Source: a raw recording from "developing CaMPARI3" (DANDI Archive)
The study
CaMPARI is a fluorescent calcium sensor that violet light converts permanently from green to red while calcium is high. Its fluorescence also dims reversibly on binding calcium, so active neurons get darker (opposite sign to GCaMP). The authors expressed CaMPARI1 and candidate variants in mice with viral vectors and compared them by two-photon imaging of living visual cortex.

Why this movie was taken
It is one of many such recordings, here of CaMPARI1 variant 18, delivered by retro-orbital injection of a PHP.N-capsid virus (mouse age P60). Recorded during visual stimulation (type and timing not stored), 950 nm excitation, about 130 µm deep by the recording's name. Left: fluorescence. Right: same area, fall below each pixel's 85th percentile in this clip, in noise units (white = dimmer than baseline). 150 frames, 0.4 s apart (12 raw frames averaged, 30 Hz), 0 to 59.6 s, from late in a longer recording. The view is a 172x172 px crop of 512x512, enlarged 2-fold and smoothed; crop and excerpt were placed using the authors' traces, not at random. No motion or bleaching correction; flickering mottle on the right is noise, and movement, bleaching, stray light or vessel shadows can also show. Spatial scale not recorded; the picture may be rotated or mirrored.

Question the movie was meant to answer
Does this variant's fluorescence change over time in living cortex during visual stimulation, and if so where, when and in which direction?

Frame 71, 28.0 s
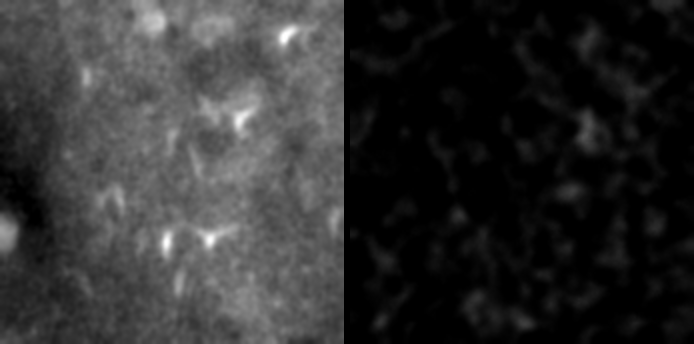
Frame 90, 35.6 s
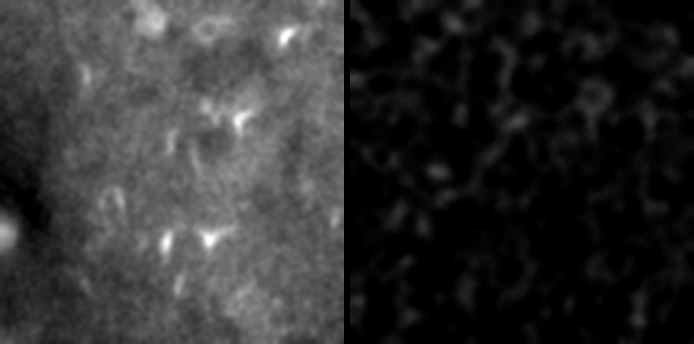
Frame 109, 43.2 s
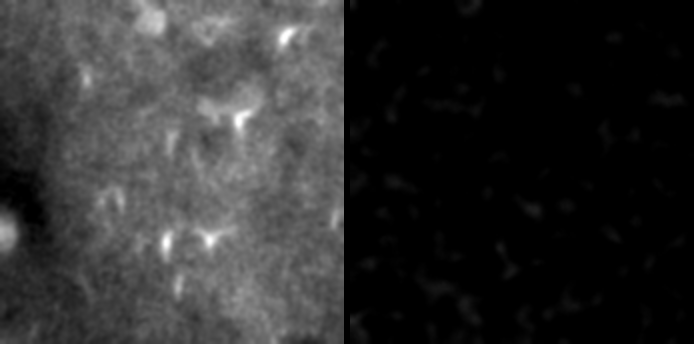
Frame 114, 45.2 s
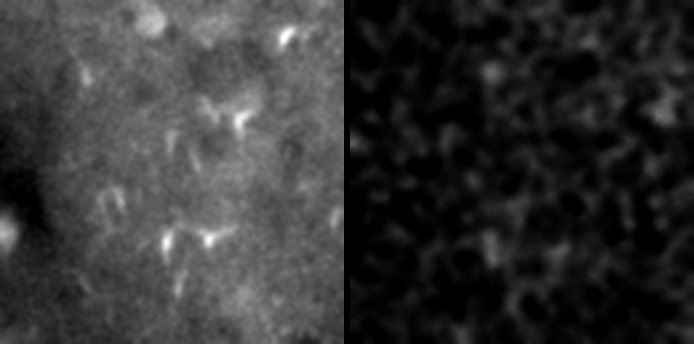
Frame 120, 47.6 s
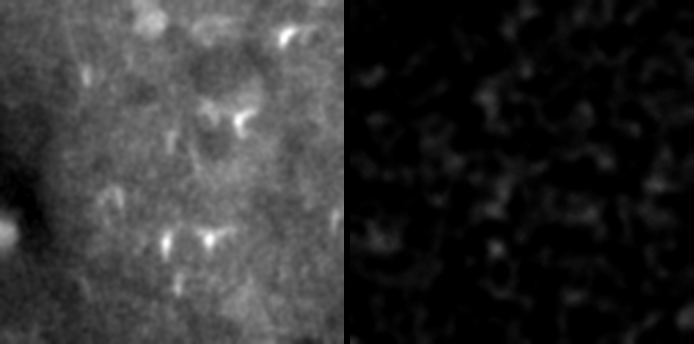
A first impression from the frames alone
The one clear neuronal event has two stages: a weak ring about 1 s before the expected 8 s onset, then a steep fall on time. Seen: the site is a weak ring about 4% down at 35.6 s, holds until 36.8 s, falls steeply from 37.2 s to about 15% at 38.0 s, and is back by about 42.8 s. Neighbouring on-cycle bouts start near 44.4 and 52.8 s. Counting back in 8 s steps puts the expected onset near 36.4 to 36.8 s, so the ring comes early and the steep fall comes about on time. This neuron also follows the start of the shared dimming, whereas the far-edge cell leads it. Inference: sparse spontaneous or anticipatory firing may precede a stimulus-driven burst. Alternatively, sensor dimming may be nonlinear, so a steady ramp in spike rate looks like two steps.

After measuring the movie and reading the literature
One neuron dims slightly, then strongly
In one event from one mouse visual-cortex neuron, fluorescence falls by about 3% more than its surroundings and then, about two seconds later, by 13%, but nothing shows that the early fall is a separate stage or that it anticipated the stimulus.

The decisive tests, alignment to the gratings, 30 Hz frames and later repeats, cannot be run here, so the claim that this neuron fires ahead of schedule stays untested. What follows concerns one event in one cell.

A hazy cell body in superficial visual cortex dims once, clearly, in this minute: 14% by 38.0 s, recovering by about 42.6 s, with no more than 0.03 pixel of image movement. With this sensor dimming most simply means a calcium rise and firing (inference). The clip was chosen for its clearest dip, so the presence of a large event is no surprise.

The first reader saw two stages. This is partly right. After subtracting the surrounding tissue the cell is about 3% down from 35.6 to 36.4 s, then plunges between 36.8 and 38.0 s. The step survives neuropil regression, is rare at random sites (p=0.006), and favours two steps over one (p=0.017; p=0.03 on repetition). Blurring in time is too short to create it. Yet the cell's innermost pixels slope without a plateau, similar 'rings' occur across the field in the same frames, and the cell shows an equal excess fall at 30.8 s with no burst. The early step is therefore only marginally secure.

It coincides with a dimming of the whole field, steepest at 35.2 s, which supplies about half of the raw early fall. I first thought that the cell simply joins shared bouts. Testing this went against it: a clear excess fall accompanied 1 of 6 strong field dimmings. The plainer reading is an uneven build-up of one response, weak then strong, or a chance fluctuation before a single burst.

Was it early? The recording length, 9640 frames, equals 40 trials of 241 frames, matching 8 directions x 5 repeats of 4 s grating plus 4 s grey in a related CaMPARI study; that match is inference. On this clock, field signals lock strongly in 2 of 5 other movies, marginally here (p=0.046), and not in 3. Steepest falls come 2.6-3.8 s into the trial, so the steep fall near 37.3 s may be on time; but an onset near 34-35 s is not excluded and would dissolve the puzzle.

In the other five movies a flat plateau is clear in none; a slow-then-fast onset passes the same test in one, in the same mouse. Ramping before predictable visual onsets is already described in V1. This single event adds nothing firm to that, and I rate it ordinary.

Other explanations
(1) Chance: shared dimming plus an ordinary downward fluctuation just before a single-step burst. For: equal fluctuation at 30.8 s, 1.9% of other times as low, modest p values. Against: early excess is continuous with the burst. About 25%.
(2) A real stimulus onset at about 34-35 s, with a small onset response and a later steep one. For: a trial boundary counted from the recording start falls at 34.3 s, and the field falls 0.9 s later. Against: locked movies fall 2.6-3.8 s after the boundary. Cannot be tested without stimulus times. About 13%.
(3) Weak participation in a field-wide bout, then a separate burst. For: same frames. Against: excess fall in 1 of 6 bouts. About 6%.
(4) Anticipatory firing. Untested; one trial, unknown onset. About 2%.
(5) Nonlinear sensor dimming. Untested; no consistent kink in other events. About 3%.
(6) Motion, focus, bleaching. In-plane shift <=0.03 px; the bright neighbour stays. About 1%.

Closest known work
Nearest: PMC9871923 (opened): same sensor family, reversible dimming of V1 neurons to gratings, probably the same protocol; it reports amplitudes and tuning, no two-stage onset in the passages read. What is left as new is only the onset shape of one event in variant 18, which is not established.
PMC10849505 (opened): V1 L2/3 cells ramp before the end of an 800 ms grey gap, present at baseline and unchanged by training; same: activity before a predictable onset; differs: population data with known timing.
PMC5519560 (opened): V1 neuropil fluctuations coherent to at least 200 um and contaminating somata (about 0.6); same: field-wide bouts; differs: OGB/GCaMP sensors.
PMC10570384 (opened at passages): 4 s grating + 4 s grey with jGCaMP7s; supports only the inferred cycle.
PMC6202339 (opened at passages): CaMPARI2; the passages seen do not test in vivo nonlinearity of dimming.

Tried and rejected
Ring shape: matches ordinary mottle. Whole early step as neuropil contamination: residual of about 2.5-3.7% with surrounds 18-28, 22-36, 30-60 and 60-110 px and after regression. Temporal blur as the cause: rejected. My own earlier reading, that the cell joins shared bouts weakly: excess in 1 of 6 bouts. Motion: none in plane; the first attempt failed. The 8 s cycle as a firm clock in this movie: weak; steep field falls at 4.0, 13.2, 18.8, 24.0, 35.2, 44.4 and 53.2 s are irregular. Edge cell leading the field: seen in the one 13-14 s bout, one event only. Not possible: stimulus alignment, 30 Hz frames, full recording.

